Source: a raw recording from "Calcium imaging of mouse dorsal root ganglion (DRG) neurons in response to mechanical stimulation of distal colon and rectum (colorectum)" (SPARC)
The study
The authors image whole ganglia, ex vivo and still connected to the colorectum, to characterise how colorectal sensory neurons respond to mechanical stimuli (distension, mucosal shear) and to chemicals, and where these neurons lie.

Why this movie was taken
It is one of many recordings made across ganglia and stimuli, not chosen for what it shows. It films the L6 DRG of a male mouse (26.4 weeks, zymosan group, not explained in the record). VGLUT2 sensory neurons express GCaMP6f (brighter when calcium rises); widefield. The stimulus, read from the file name, is fluid flow along the colorectal lining; onset times are not recorded. 'Lyr2' is not explained. Top: fluorescence as deposited, reduced in size. Bottom: same field, aligned, showing each spot's rise over baseline relative to its surroundings (black none, white 4%), lightly smoothed; it hides field-wide changes, and movement, focus shifts or debris can light it up. Rings or crescents there are probably dust. 175 frames, about 0 to 35 s (timed from other recordings); one frame in 12 kept, so brief events can be missed. Scale unknown. Few neurons of a ganglion serve the colon.

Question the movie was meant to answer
Do any neurons in this ganglion change their calcium signal during the recording and, if so, which, when and for how long?

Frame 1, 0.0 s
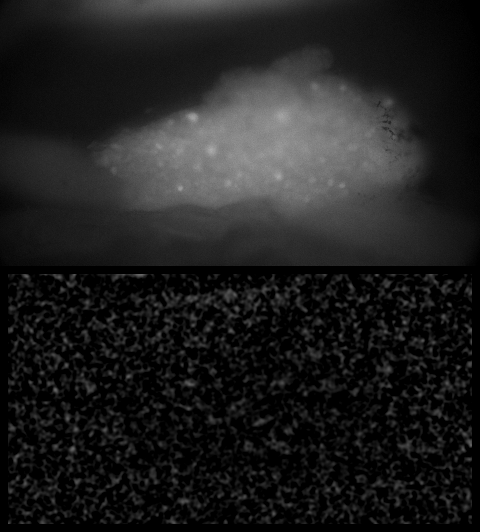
This is an L6 dorsal root ganglion, a cluster of sensory cell bodies whose axons split, one branch running to peripheral tissue and the other to the spinal cord. From other work, L6 afferents reach the mouse distal colon and rectum largely through the pelvic nerve. Flow shearing the lining would probably open mechanically gated channels in their endings, directly or through signals from the epithelium. Spikes then travel to the ganglion and invade the soma, where voltage-gated channels admit calcium and GCaMP6f brightens within a fraction of a second, decaying more slowly. Since most L6 neurons serve skin, muscle or other pelvic organs, only a few somata should respond. Zymosan is used elsewhere to sensitise colonic afferents, but its role here is not stated.

At the start the ganglion looks quiet. Scattered small somata stand out from a diffuse glow of out-of-focus neurons and neuropil, but their brightness probably reflects indicator content, resting calcium or depth rather than firing, because the change map shows only faint speckle with no convincing soma-sized rise. Dark branched marks at one end of the ganglion are probably pigment cells on its capsule. Whether flow has begun cannot be told.

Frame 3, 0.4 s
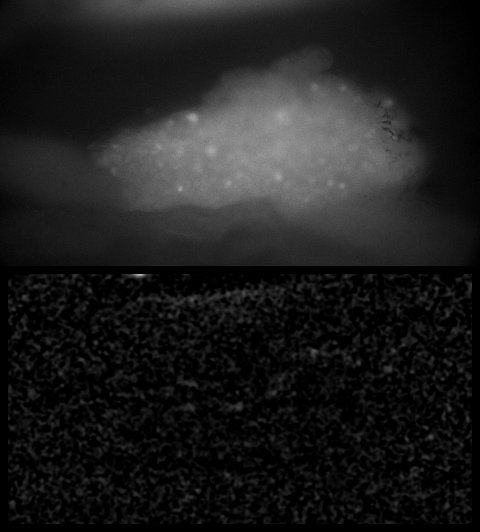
No neuron has visibly responded over this 0.4 s. The somata keep the same relative brightness, and the change map shows no compact rise that appears and grows as calcium entry from a spike burst should. Weak patches over a few of the brightest somata stay near the level of the speckle and were partly there at the start, so slight tissue movement or a focus shift explains them better than several neurons firing together. The strongest signal lies outside the ganglion, at the border of the blurred neighbouring tissue, and probably reflects that tissue moving.

This silence suits afferents at rest: DRG somata usually fire little without input from the periphery. It does not show that colonic neurons ignore shear, since flow may not have started. In this kind of preparation a single spike usually lifts a soma's GCaMP6f by more than 3% (PMC6513768), so a well-focused cell should show even sparse firing, but neurons lying deeper could fire unseen.

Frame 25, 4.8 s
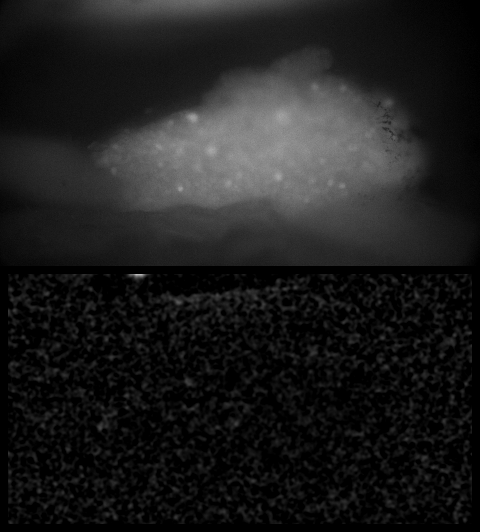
The ganglion remains essentially silent, with one tentative exception: a small spot at its tapered end, where a few small somata lie near the edge. There the change map shows a faint patch from about 2.6 s that stays in nearly the same place to 4.8 s. Its persistence sets it apart from the flickering speckle, and a neuron firing at a low, sustained rate could hold calcium slightly raised like this. However, it stays far below the top of the 4% scale, does not climb, and no soma there visibly brightens in the raw fluorescence. A slight shift of the ganglion's edge explains it about as well, so it is only a candidate.

The weak patches over other bright somata have faded or hover near the speckle, which supports the earlier reading of movement or focus change rather than shared firing. Nothing yet indicates a response to shear; flow may not have begun, or any colonic neurons here may be below threshold.

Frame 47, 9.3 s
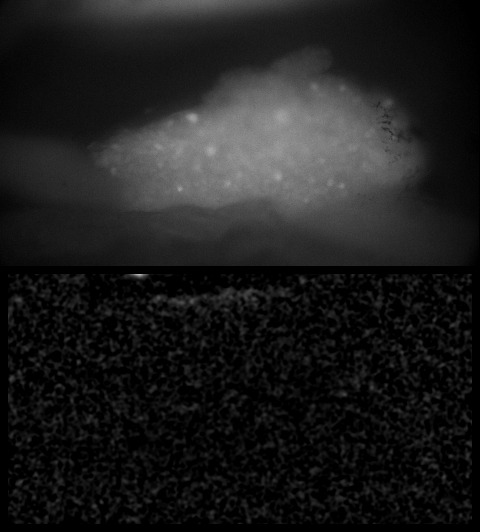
The sensory neurons show no clear transient through 9.3 s, but the preparation has begun to move. From about 6.5 s the ganglion, almost still over the previous seconds, jostles back and forth by a small fraction of a soma's width. Repeated jostling also begins several seconds into other flow recordings of this ganglion, whereas its distension recordings shift more slowly, so flow delivery is a probable cause, though no onset is recorded. Thin streaks along the lower margin of the pigmented end, clearest at about 7.8 s and gone by 9.3 s, look like a fold or fibre sliding with this motion.

Two small spots inside the ganglion, between the lobe and the pigment, rise by roughly 1 to 2% between 7 and 9 s, while a third patch beside them is briefer. In distension recordings of this ganglion, a soma in the place of the spot nearer the pigment brightens in steps as pressure is probably stepped up, so weak firing of a mechanosensitive afferent is plausible. The spots appear as the jostling starts, however, so displacement could contribute.

The candidate at the tapered end loses support: its faint patch sinks into the speckle, apart from a brief flicker nearby at about 6.8 s.

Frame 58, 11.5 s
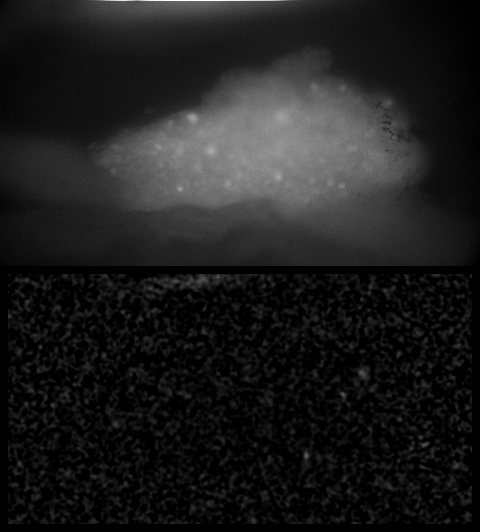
A small neuron near the ganglion's lower margin, toward the pigmented end, fires: this is the first clear calcium transient of the recording. Its soma is at baseline at 10.9 s, about 4% brighter at 11.1 s and back to half that height by 11.5 s. Calcium entering during one or a few spikes would give this abrupt rise, and GCaMP6f then dims as the soma clears it; in this kind of preparation a single spike usually adds more than 3% (PMC6513768). The brightening is present in the fluorescence itself, although too small to see by eye, and it stays confined to one compact soma.

Movement is a poor explanation, because the ganglion's small jostling was already under way and does not change when this cell lights. The streaks below the pigmented end return at 9.7 and 11.1 s, so that shift was not a single event.

The two spots between lobe and pigment are raised for much of the interval. The one nearer the pigment waxes and wanes, nearly vanishing at 10.9 s and clear again at 11.5 s, while the other is steadier. Weak repeated firing there is possible, but so is displacement, and none of these cells can yet be tied to shear.

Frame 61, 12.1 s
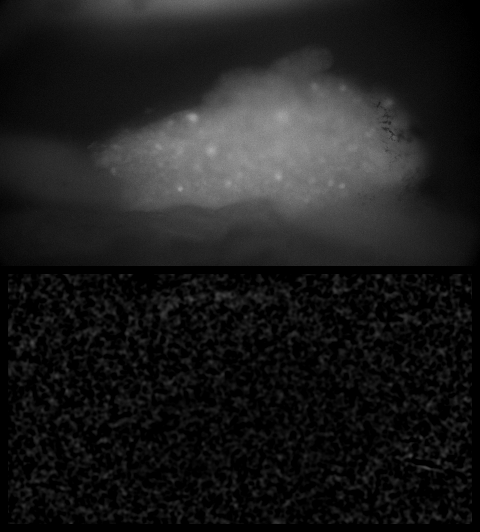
The small neuron near the lower margin clears its calcium after firing. Its signal slopes down from about 2% at 11.5 s to about 1% by 11.9 s, completing a decay that began at 11.1 s with a time constant near 0.8 s. That graded fall is what pumps and mitochondria, followed by GCaMP6f releasing calcium, would produce after one or a few spikes; in this kind of preparation the signal usually returns to baseline within 1 to 2 s (PMC6513768). A blink or a shift of the tissue would not leave such a slope.

The two spots between the lobe and the pigment are still distinct at 11.7 s, weaker at 11.9 s and near the speckle at 12.1 s. The neighbouring tissue beyond the ganglion shifts during the same interval, and its border signal falls away at 11.9 s, so displacement explains at least part of their change. The streak below the pigmented end sharpens by 12.1 s, so the two ends of the ganglion do not change in phase. What moves the tissue, flow or gut contraction included, remains unknown, and no other neuron shows a new rise.

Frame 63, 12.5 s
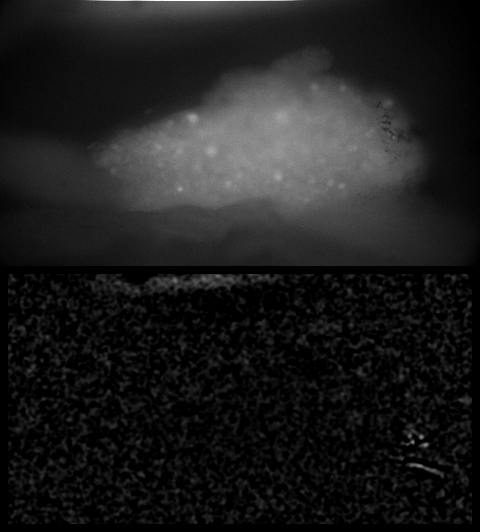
No neuron fires clearly here, but the pigmented end of the ganglion deforms more strongly than before. At 12.3 s, and more clearly at 12.5 s, several small broken spots light up near its lower margin while the streak below them thickens. The spots lie where faint dark branches of the presumed pigment cells were visible at 12.1 s and are now less distinct. Capsule movement or tilt would uncover the fluorescence those branches were blocking, producing fragments smaller and more irregular than a soma filling with calcium.

The spots between the lobe and the pigment begin to return at 12.5 s. They sit well away from these fragments, as compact points in their earlier places, so uncovered pigment does not account for them; they may be weakly active somata or somata moving through focus.

The blurred tissue beyond the ganglion changes in the same frames, suggesting that one disturbance moves both. Flow in the colon, muscle contraction or handling could cause it, so it cannot be taken as flow onset. The bright somata elsewhere keep their relative brightness, and the lower-margin neuron stays at baseline.

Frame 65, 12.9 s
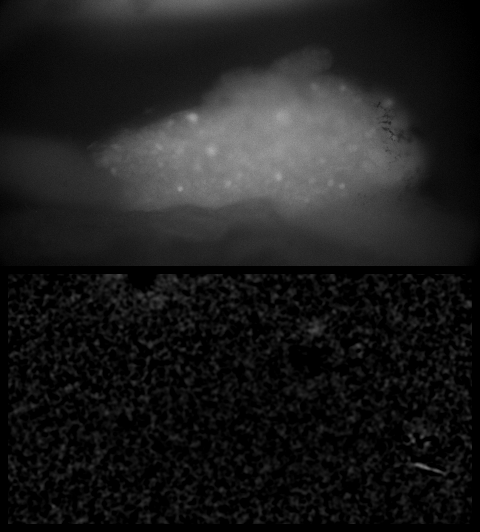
No neuron fires convincingly here; the tissue is still shifting, and the movement now reaches the ganglion's upper lobe. From 12.7 s a diffuse patch rises at the base of this lobe, above a broad area that falls below baseline, and both persist at 12.9 s. A paired gain and loss suits tissue tilting or sliding, since calcium entry would brighten one soma without dimming its neighbours, although the map's comparison with surroundings could exaggerate the dark side. The small soma beneath the lobe also looks less distinct, as a focus change would make it. Weak activity in a deep, blurred neuron cannot be excluded.

At the pigmented end, the broken spots fade by 12.9 s while the streak persists but thins, so that deformation seems to be partly relaxing. The tissue beyond the ganglion loses its bright edge in the same interval, supporting a shared disturbance, still of unknown cause.

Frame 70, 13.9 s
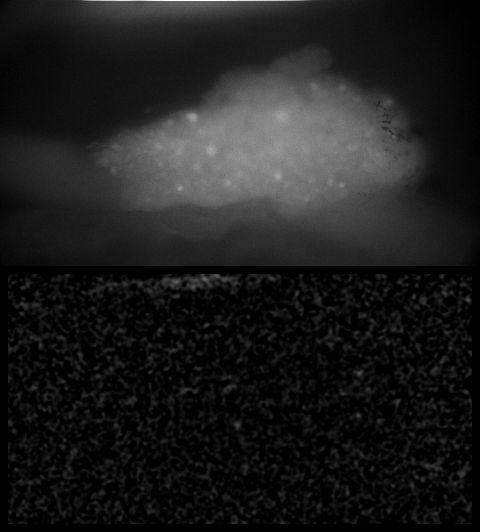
No neuron fires convincingly, and the upper-lobe signal now looks even more like tissue motion than calcium. The lobe's patch and the dimmer area beneath it are gone at 13.1 s, return faintly at 13.5 and 13.7 s, then vanish at 13.9 s. The border of the neighbouring tissue does roughly the reverse, strongest at 13.3 and 13.9 s when the lobe patch is absent. One small rocking or sliding movement could produce both; a soma loaded with calcium would instead decay steadily. Such repetition within a second suggests recurring jostling, whose source remains unknown, rather than a single slow gut contraction.

At the pigmented end, the streak weakens unevenly and is nearly lost by 13.9 s, as if the deformed margin is settling back.

Two small spots need separating from this motion. The one between the lobe and the pigment is back in its earlier place from 13.3 s and clearly above the speckle by 13.9 s. The other is new: a mid-ganglion soma rises by about 1% at 13.7 and 13.9 s. In other recordings of this ganglion a soma in this place brightens repeatedly, including before any movement, so low-rate firing is the likelier reading of the second spot, though the rise is still small.

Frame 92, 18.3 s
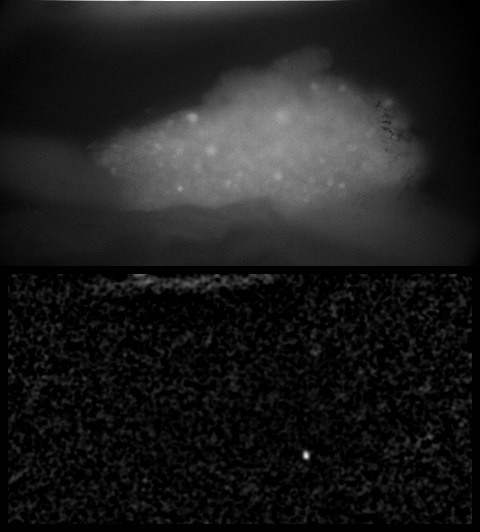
The small neuron near the lower margin is firing repeatedly. Its soma brightens by about 4.5% at 14.5 s, 6% at 16.7 s and nearly 8% at 17.9 s, each time within one sampled step, and after the first two it sinks almost to baseline over 0.8 to 1 s; at 18.3 s the third is still decaying. Calcium entering with one or a few spikes and then being cleared gives exactly this sawtooth, and the same soma produced the transient at 11.1 s. Neither a faulty pixel nor a shift would repeatedly rise fast and fall slowly, and the signal does not follow the jostling.

Shear is not the obvious driver. In other recordings of this ganglion, with flow or distension, a soma in this place fires similar transients, some before the tissue moves at all, so ongoing discharge is the likelier reading.

The mid-ganglion soma also becomes active, more slowly: its rise builds to nearly 3% at 15.5 to 15.7 s and is gone by about 16.1 s. A train of spikes that gradually accelerates and stops could do this, and no shift matches its course. The spots between lobe and pigment fluctuate throughout, and the border of the tissue beyond the ganglion stays mostly raised.

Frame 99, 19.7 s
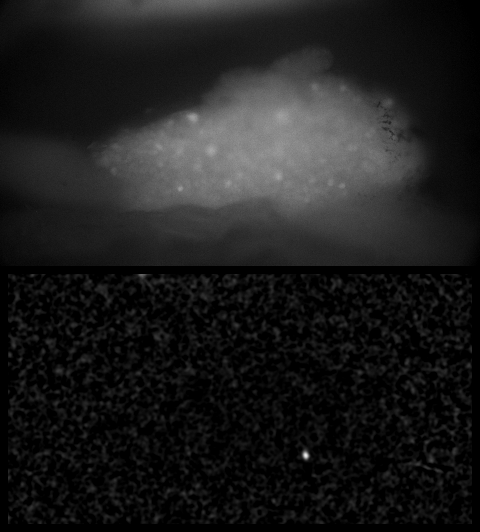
The small neuron near the lower margin keeps firing. Its soma dims from about 5% above baseline at 18.3 s to 2% at 19.1 s, jumps to nearly 8% at 19.3 s and has already fallen to about 5% at 19.7 s. This is a fresh burst of one or a few spikes, arriving before the calcium from the last one was cleared, followed at once by decay. There is no plateau: the change map only looks steady because the rise exceeds the top of its scale. The intervals since 14.5 s shorten from about 2 to 1.3 s, so the cell is speeding up, and each new transient starts from a higher floor.

The neighbouring tissue's border stays raised until 19.3 s, then falls away by 19.7 s, while a faint streak returns at the pigmented end. The neuron's rise precedes this displacement and its decline is as smooth as before, so tissue movement is unlikely to produce it.

The spot between lobe and pigment nearest the pigment flickers weakly, and no other neuron shows a clear transient. One repeatedly active cell could be a colonic afferent, but similar firing in recordings where the tissue was still makes spontaneous or ongoing discharge more likely than a response to shear.

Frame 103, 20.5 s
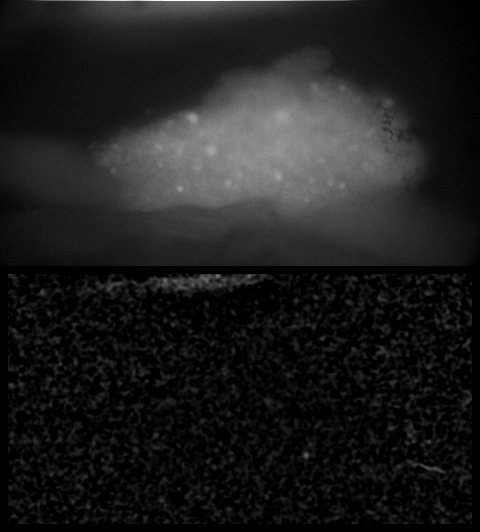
The small neuron near the lower margin ends its run of firing and clears its calcium. Its soma dims from about 5% above baseline at 19.7 s to 2% by 20.3 to 20.5 s, with no new jump, after a run in which bursts had come every 1.2 to 2.2 s. Once spikes stop, pumps and mitochondria probably remove the calcium and GCaMP6f dims along this kind of smooth slope, here with a time constant near 1 s. That is a little slower than after its smaller transients, as expected when more calcium has entered.

Tissue movement continues: the neighbouring border rises again by 19.9 s, while the streak and broken spots at the pigmented end peak at 20.3 s and weaken by 20.5 s. The neuron's decline began before the border shifted and does not follow that rise and fall, so the two look independent. The spot between lobe and pigment nearest the pigment brightens and fades once, partly in step with the displacement. No other neuron fires clearly, and nothing ties the lower-margin cell to the colon.

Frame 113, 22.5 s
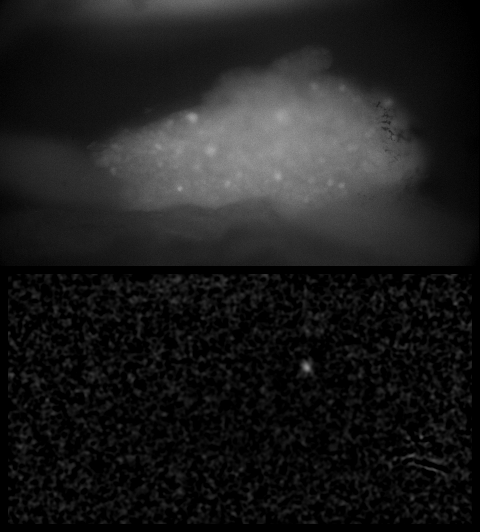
A second neuron, in the upper ganglion just below the lobe, starts to fire as the lower-margin cell finishes clearing calcium. The lower cell is back near baseline by about 21.3 s. From 21.5 s a soft, soma-sized spot rises below the lobe, reaches about 2% at 21.7 s, dips, then climbs to about 3.5% by 22.5 s. A few early spikes followed by a stronger burst could load calcium in these two steps, and its soft edge would suit a soma slightly below focus.

The second step coincides with movement: the neighbouring tissue's border signal drops away and paired streaks form at the pigmented end. A focus change could therefore contribute, but the first rise preceded this shift, and the many earlier swings of the border lit nothing in this place, so firing is the better explanation.

The two spots between lobe and pigment brighten together at 21.9 and 22.1 s and fade by 22.5 s, again over a displacement; whether they are weakly active somata or moving ones stays open.

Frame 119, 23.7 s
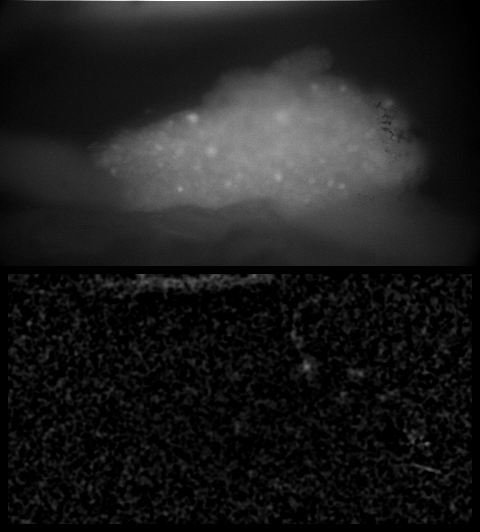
The upper neuron below the lobe fires in at least two bouts. Its soma stays about 3.4% above baseline through 22.7 s, falls to about 1% by 22.9 s and lower by 23.3 s, then rises again to about 2% at 23.5 and 23.7 s. A burst, partial clearance and a second, weaker burst would give this course.

Movement overlaps with it: the streaks at the pigmented end fade over the same steps as the first fall, and when the spot returns, weak patches appear along the lobe's edge and toward the pigment while the neighbouring tissue's border rises. Those patches suit a rocking ganglion better than several neurons firing at once. The spot itself is different, because it keeps a compact shape in one place, whereas equally large border swings over the previous seconds left it dark. Displacement may therefore modulate its brightness but is unlikely to create it.

The lower-margin neuron stays silent, so its activity was episodic, and a faint rise in the mid-ganglion soma by 23.7 s may be the start of another bout there.

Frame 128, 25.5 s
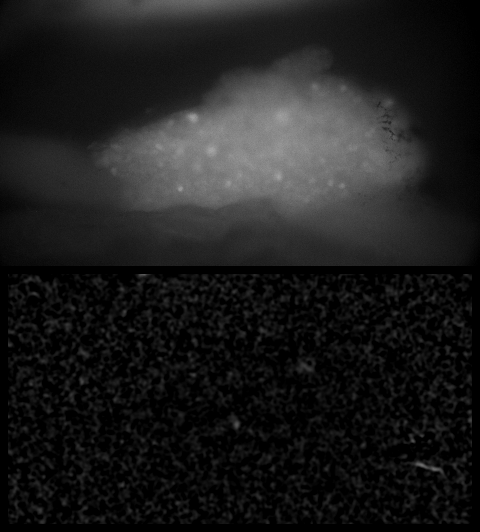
The mid-ganglion neuron fires a clear burst. Its soma climbs from about 1% at 23.9 s to 4% at 24.3 s, holds near 2% to 24.7 s and is close to baseline at 24.9 s; a second, smaller rise of nearly 2% follows at 25.3 to 25.5 s. Spike bursts admitting calcium that the soma then clears would produce both pulses. They arise in the same place as the slower rise that peaked near 15.5 s, so this is probably the same cell, and similar repeated pulses come from this place in other recordings of the ganglion.

The signal follows neither movement marker closely: it disappears while the neighbouring tissue's border is still raised, and returns as that border falls and the streak at the pigmented end strengthens.

The upper neuron below the lobe stays active alongside it, fluctuating between about 1 and 3% until 24.9 s even though the streak vanishes at 24.1 s, then drops to about 1% from 25.1 s. Its episode has lasted over 3 s. Two upper and central neurons are thus active together for about a second, with no steady response that could be tied to shear.

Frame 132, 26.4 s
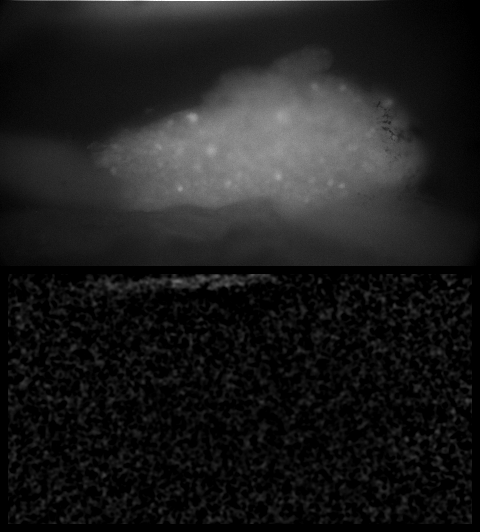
The two upper and central neurons come back to baseline, one after the other. The cell below the lobe had already dropped by 25.1 s and trails off at about 1% until 26.1 s, while the mid-ganglion cell's second pulse fades between 25.7 and 26.0 s. Each soma is probably clearing the calcium left by its last spikes; because their declines start about half a second apart, one tilt of the ganglion need not explain both.

Meanwhile the neighbouring tissue's border rises from 25.7 s and stays raised to 26.4 s. The streak at the pigmented end lasts until 25.9 s, with broken spots above it, and is gone by 26.1 s, so the whole preparation seems to swing to another position. The mid-ganglion pulse did come as the border fell and went as it rose, so movement may have shaped this weaker pulse, whereas the brighter one at 24.3 s came while the border held steady.

The lower-margin neuron remains silent, and no lasting response to shear is evident among these three cells.

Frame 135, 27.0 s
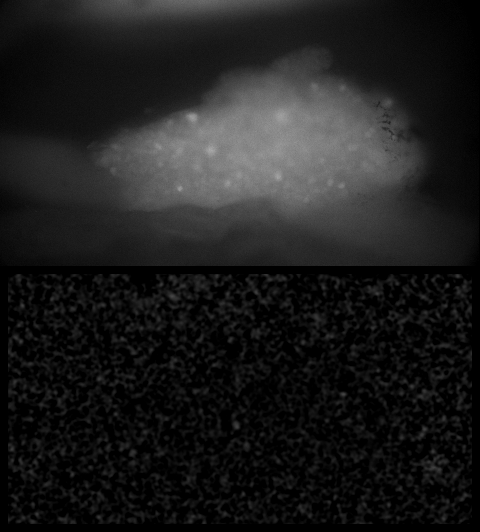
The ganglion is quiet for most of this interval, and the preparation swings back from the position it reached at 26.1 s. The neighbouring tissue's border stays raised through 26.6 s, weakens by 26.8 s and is nearly lost at 27.0 s, as that blurred tissue extends further into view. During the same steps, faint streaks form at the pigmented end at 26.8 s and give way to a broken patch at 27.0 s. This repeats the earlier alternation between the two sites, as expected if one recurring displacement moves both, although its source is still unknown.

The mid-ganglion soma rises by about 1.7% at 27.0 s, probably the start of another pulse in the cell that fired at 24.3 s. It again arrives as the border falls, so tilt could contribute, but most falls of that border have left this soma dark. The spots between lobe and pigment brighten at 26.6 s, and only the one nearer the lobe is still raised at 27.0 s. The upper and lower-margin neurons remain silent, and none of these cells holds a sustained rise.

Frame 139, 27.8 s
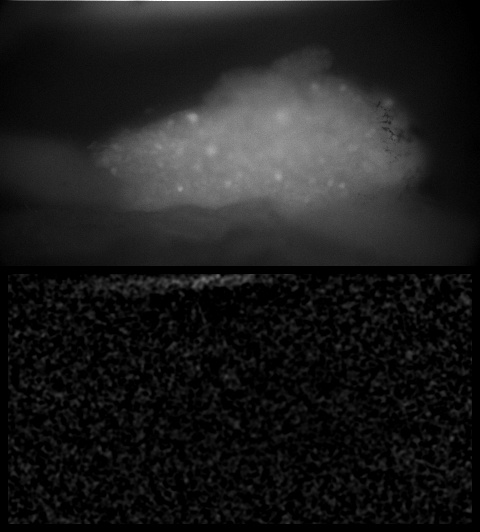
The mid-ganglion neuron fires another short, weak burst. Its signal, up since 27.0 s, peaks at about 2% at 27.4 s, weakens at 27.6 s and is nearly lost by 27.8 s. A few spikes admitting calcium that the soma then clears would give this graded course in one place. It strengthens while the neighbouring tissue's border rises again from 27.2 s, after first appearing as that border fell, so it follows neither direction of the displacement.

Movement still competes in part. Of the two spots between the lobe and pigment, the one nearer the lobe rises and fades over much the same steps while the one nearer the pigment stays near the speckle, and a streak forms at the pigmented end at 27.4 s and weakens by 27.8 s. One displacement could light several sites, but it should then light both neighbouring spots. The burst is about half the size of the one at 24.3 s, and like the earlier ones it ends within a second, so this cell is discharging in pulses and shows no sustained response to shear.

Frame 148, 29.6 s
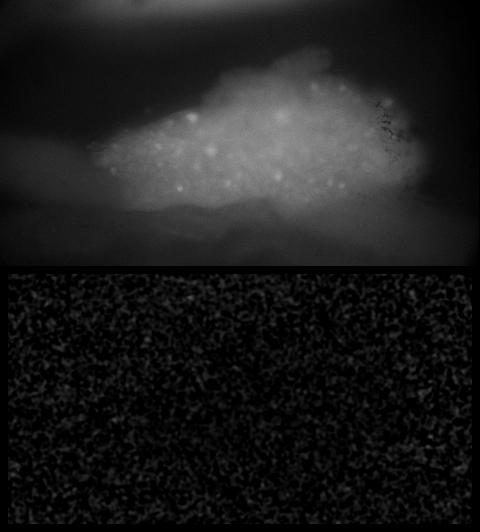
The small neuron near the lower margin, between mid-ganglion and the pigmented end, fires again. Its soma is at baseline at 28.2 s, 4% brighter at 28.4 s, 3% at 28.6 s, near 1% by 29.0 s and then tails off toward 29.6 s. Calcium entry during one or a few spikes, followed by slower clearance, gives this step and slope, and it closely matches the first transient at 11.1 s in size and decay. A single transient after about 7 s of silence supports intermittent discharge over a sustained response to shear.

Movement overlaps with it but has a different course. Diffuse patches near the upper lobe grow to about 28.8 s and are still there at 29.0 s, as the neuron fades, while a streak at the pigmented end peaks at 28.6 s. All are gone by 29.4 s, and the neighbouring tissue's border settles by 29.6 s.

The spots between lobe and pigment, raised on and off since about 8 s, brighten again near 28.6 s and drop to the speckle by 29.6 s, just as the border settles. An end of weak firing or a change of position could explain that. The mid-ganglion and upper cells show no separate burst.

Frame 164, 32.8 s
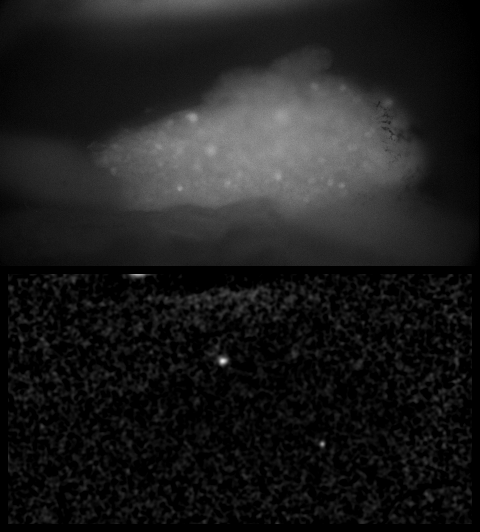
A neuron near the ganglion's upper margin, between the lobe and the tapered end, gives a large and sustained signal. Its soma starts to brighten at about 30.2 to 30.8 s, climbs to about 7% by 31.4 s, holds at 6 to 8% to 32.6 s and is only slightly weaker at 32.8 s. Spikes arriving faster than the soma clears calcium would produce this ramp of about a second and plateau of about 1.4 s.

A third cell, not the lower-margin neuron, rises with it. It lies about three soma widths from that neuron, further from the margin and nearer the pigment; it climbs from about 30.8 s to 3 to 4% at 31.8 to 32.4 s, while the lower-margin neuron stays at baseline. The mid-ganglion neuron fires one brief pulse, nearly 3% at 30.8 s.

Two separated cells rising together could share a drive, but in a distension recording of this ganglion somata in these two places fire at different times, so the overlap may be chance. The jostling grows from about 29.5 s and stops abruptly near 32.6 s, perhaps marking the end of flow; both cells hold steady across that stop, which favours calcium over movement. Neither can be called colonic from this alone.

